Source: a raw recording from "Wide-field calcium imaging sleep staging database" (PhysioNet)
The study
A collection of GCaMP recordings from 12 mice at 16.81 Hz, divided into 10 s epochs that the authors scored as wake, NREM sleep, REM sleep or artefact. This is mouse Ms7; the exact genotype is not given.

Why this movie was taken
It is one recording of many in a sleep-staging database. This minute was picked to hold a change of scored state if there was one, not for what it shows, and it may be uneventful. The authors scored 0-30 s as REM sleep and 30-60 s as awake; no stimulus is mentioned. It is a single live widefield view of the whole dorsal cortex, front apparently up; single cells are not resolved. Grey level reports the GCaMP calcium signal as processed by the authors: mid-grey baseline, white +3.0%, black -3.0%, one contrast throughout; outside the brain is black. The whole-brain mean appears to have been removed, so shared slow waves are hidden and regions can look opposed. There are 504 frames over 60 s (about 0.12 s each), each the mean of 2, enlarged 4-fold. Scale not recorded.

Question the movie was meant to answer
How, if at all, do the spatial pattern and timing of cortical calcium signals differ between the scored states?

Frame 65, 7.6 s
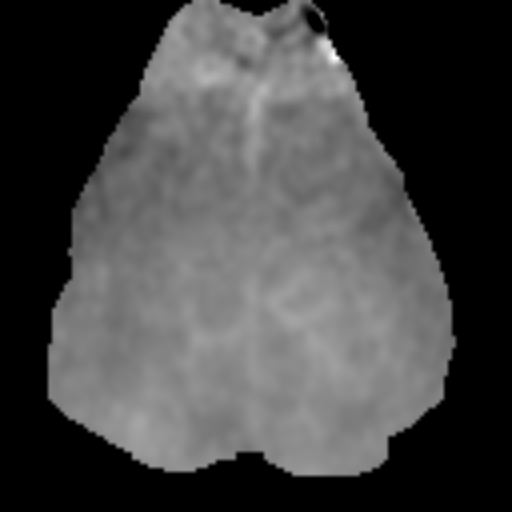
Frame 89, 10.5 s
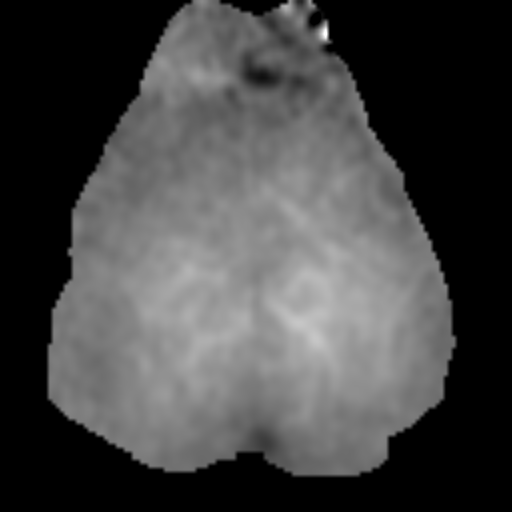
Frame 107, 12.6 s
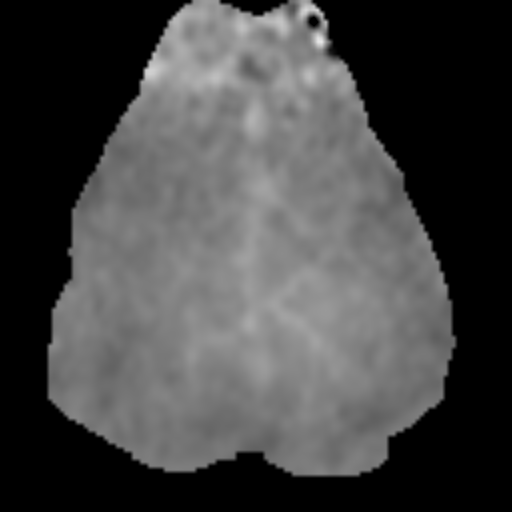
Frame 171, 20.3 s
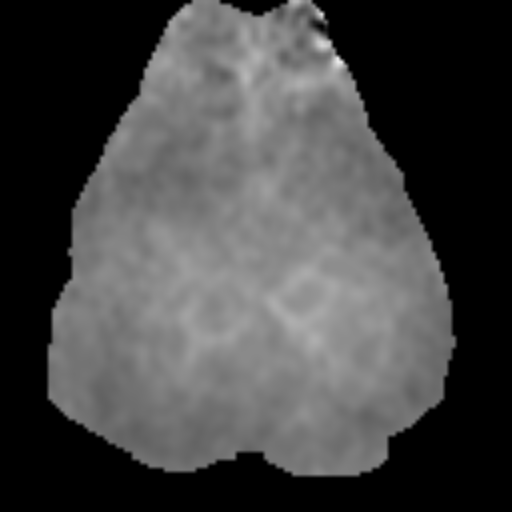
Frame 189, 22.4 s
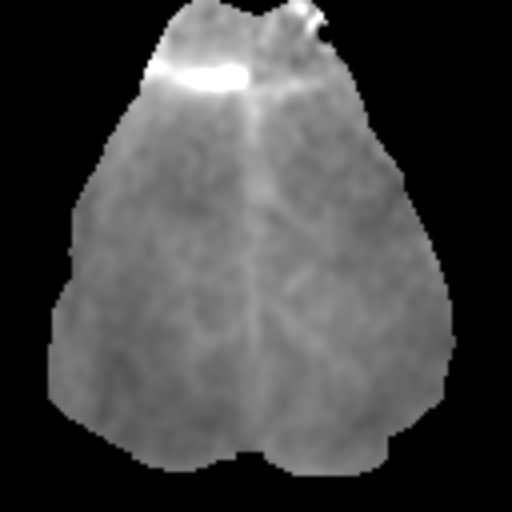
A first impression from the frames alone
The venous T has a different layout in REM and in later wake. Seen: in REM and early wake the frontal band is mostly on one side (the animal's left if the view is not mirrored; 15.4, 22.2-27.2, 34.1 s), and in the 15-17 and 22-26 s events the sinus is a bright line along most of its length. In later wake the band is mostly centred or bilateral (42.7, 43.4, 50.8, 51.3, 54.6, 58.1 s), briefly on the opposite side at 44.4 s, and it pairs with a bright rear-midline wedge while the middle sinus is faint. The summary treats these as one recurring T. Inference: two sources may be involved, such as unilateral outflow or head position in REM, and bilateral pressure, movement or mean subtraction in wake.

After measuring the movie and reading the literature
Front brain vein blinks one-sidedly; sleep link unproven
In one minute from one mouse, a bright cross-band that fits large veins at the front of the brain was stronger on one side in two of three REM-sleep events and nearly even in three later waking events, but a second recording of the same mouse and one other mouse did not follow that rule, so it is not shown to be a marker of sleep.

The claim that REM and wake have different venous layouts fails the tests that matter. Moving the state label along the trace gives as large a left-right difference in 45% of positions, and 0 of 2 other movies with REM and wake follow the rule. In fc8, from the same mouse, the left band is dark in REM; in Ms11 left weighting is larger in wake.

What is seen is narrower. At the front of the mouse brain a midline olfactory sinus meets paired rostral rhinal veins, and the sagittal sinus begins there (PMC4466257). The T has that shape and place; that it is those veins is inferred. In this minute 2 of 3 REM events are left-weighted (left 2.44 and 2.58%, right 1.27 and 1.12%), one is symmetric, and 3 of 3 later wake events are nearly even. The sign holds for 12 of 12 boxes.

The sinus part of the claim is not confirmed. Middle-sinus gain is alike in REM and wake (0.24, 0.27; matched increments 0.31, 0.34); it looks faint in wake because its baseline is lower. The rear wedge is about twice as large in wake but exists in REM and follows parietal darkening at similar slopes, as mean removal would favour.

The left band also steps by more than 1% in 0.36 s while the right stays within 0.5%: 12 times here, 5 in REM and 7 in wake, and 5 times in fc8, against none in 9 control boxes. Several measurements limit this. Twelve is what unrelated left and right traces would give (10-13). The field changes more than usual at 8 of 12 steps and is quiet at 3. The left bulb changes in the same direction at 12 of 12. An apparent outward spread holds for 3 of 6 upward steps and reverses in 3. On the other side, step maps are one-signed in 6 of 7 cases, unlike a simple sideways shift, though the one at 45.8 s has an opposite lobe; a height or lighting change would also be one-signed.

I favour residual blood signal in frontal veins and sinus (about 60%), with movement or tilt second (24%). Cause is untested: there are no raw channels, motion trace or muscle record. Blood-made fluorescence changes are known (PMC12119086), as are dural constriction in running and blood-volume rises in sleep. What remains new is only fast, one-sided steps at this place in one mouse. Averaging, clipping, mean removal and the choice of minute could shape the sizes and timings. The band should be masked, not read as cortical activity or as a sleep sign.

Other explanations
A. Real REM-wake difference in venous outflow (first reader): about 6%. For: 2 of 3 REM vs 0 of 3 wake events left-weighted. Against: shift null 0.45, rule holds in 0 of 2 other movies.
B. Head or brain movement, tilt or defocus against the bone/window step: about 24%. For: field-wide change at or above the 80th centile at 8 of 12 steps; same-direction bulb change at 12 of 12; opposite lobe at 45.8 s; flashes at the left posterior edge in wake. Against: one-signed maps at 6 of 7 steps, quiet field at 3 of 12, rim texture not unusually changed (0.84 is its highest centile). A change of height or lighting would be one-signed, so it is not excluded.
C. Mean removal or other processing: about 7% for the left band (a uniform subtraction cannot make one side step alone), but probably a large share of the rear wedge and the faint wake sinus.
D. Neural activity: about 3%; line-like shape and steps of over 1% in 0.36 s argue against.

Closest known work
Nearest: PMC12119086 (opened, passages): blood-vessel changes produce about 1% apparent fluorescence change in GFP mice; the sagittal sinus is suspected to add to this near the midline. Same: mechanism. Differs: no sleep, no frontal vein, no left-right steps.
PMC4466257 (opened, passages): median olfactory sinus, paired rostral rhinal veins around the bulbs, draining to sagittal sinus. Same: geometry. Differs: anaesthetised anatomy, no time course.
PMC4181491 (opened, abstract): dural vessels mostly constrict (-11.2%) in running, pial ones dilate. Differs: somatosensory dura, no sinus.
PMC7758068 (opened, passages): large blood-volume increases in NREM and REM. Differs: arterioles and tissue, not sinus layout.
PMC9653484 (opened, passages): occipital calcium high in REM; global signal removed, large vessels masked. Differs: discards vessels.
Left as new: only fast one-sided steps in a band at this place, in one mouse, cause untested.

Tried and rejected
Rejected: a medial-to-lateral filling front (true of 3 of 6 upward steps, reversed in 3); a clean local switch at every step (field quiet at only 3 of 12); left-right decoupling beyond chance (12 observed, shift null 10-13). Tried: event and frame indices, circular-shift null, 12 ROI choices, matched-level maps, 9 control boxes, opposite-lobe test of shift. The first fixed-threshold onset times were replaced by own-peak half times. A true motion estimate is impossible from these frames. Processing caveat: two-frame averaging limits timing to about 0.12 s, the +3% clip flattens left peaks, the mean removal opposes regions, and the minute was chosen to contain a state change; each can shape sizes and timings, and the last leaves very few events.

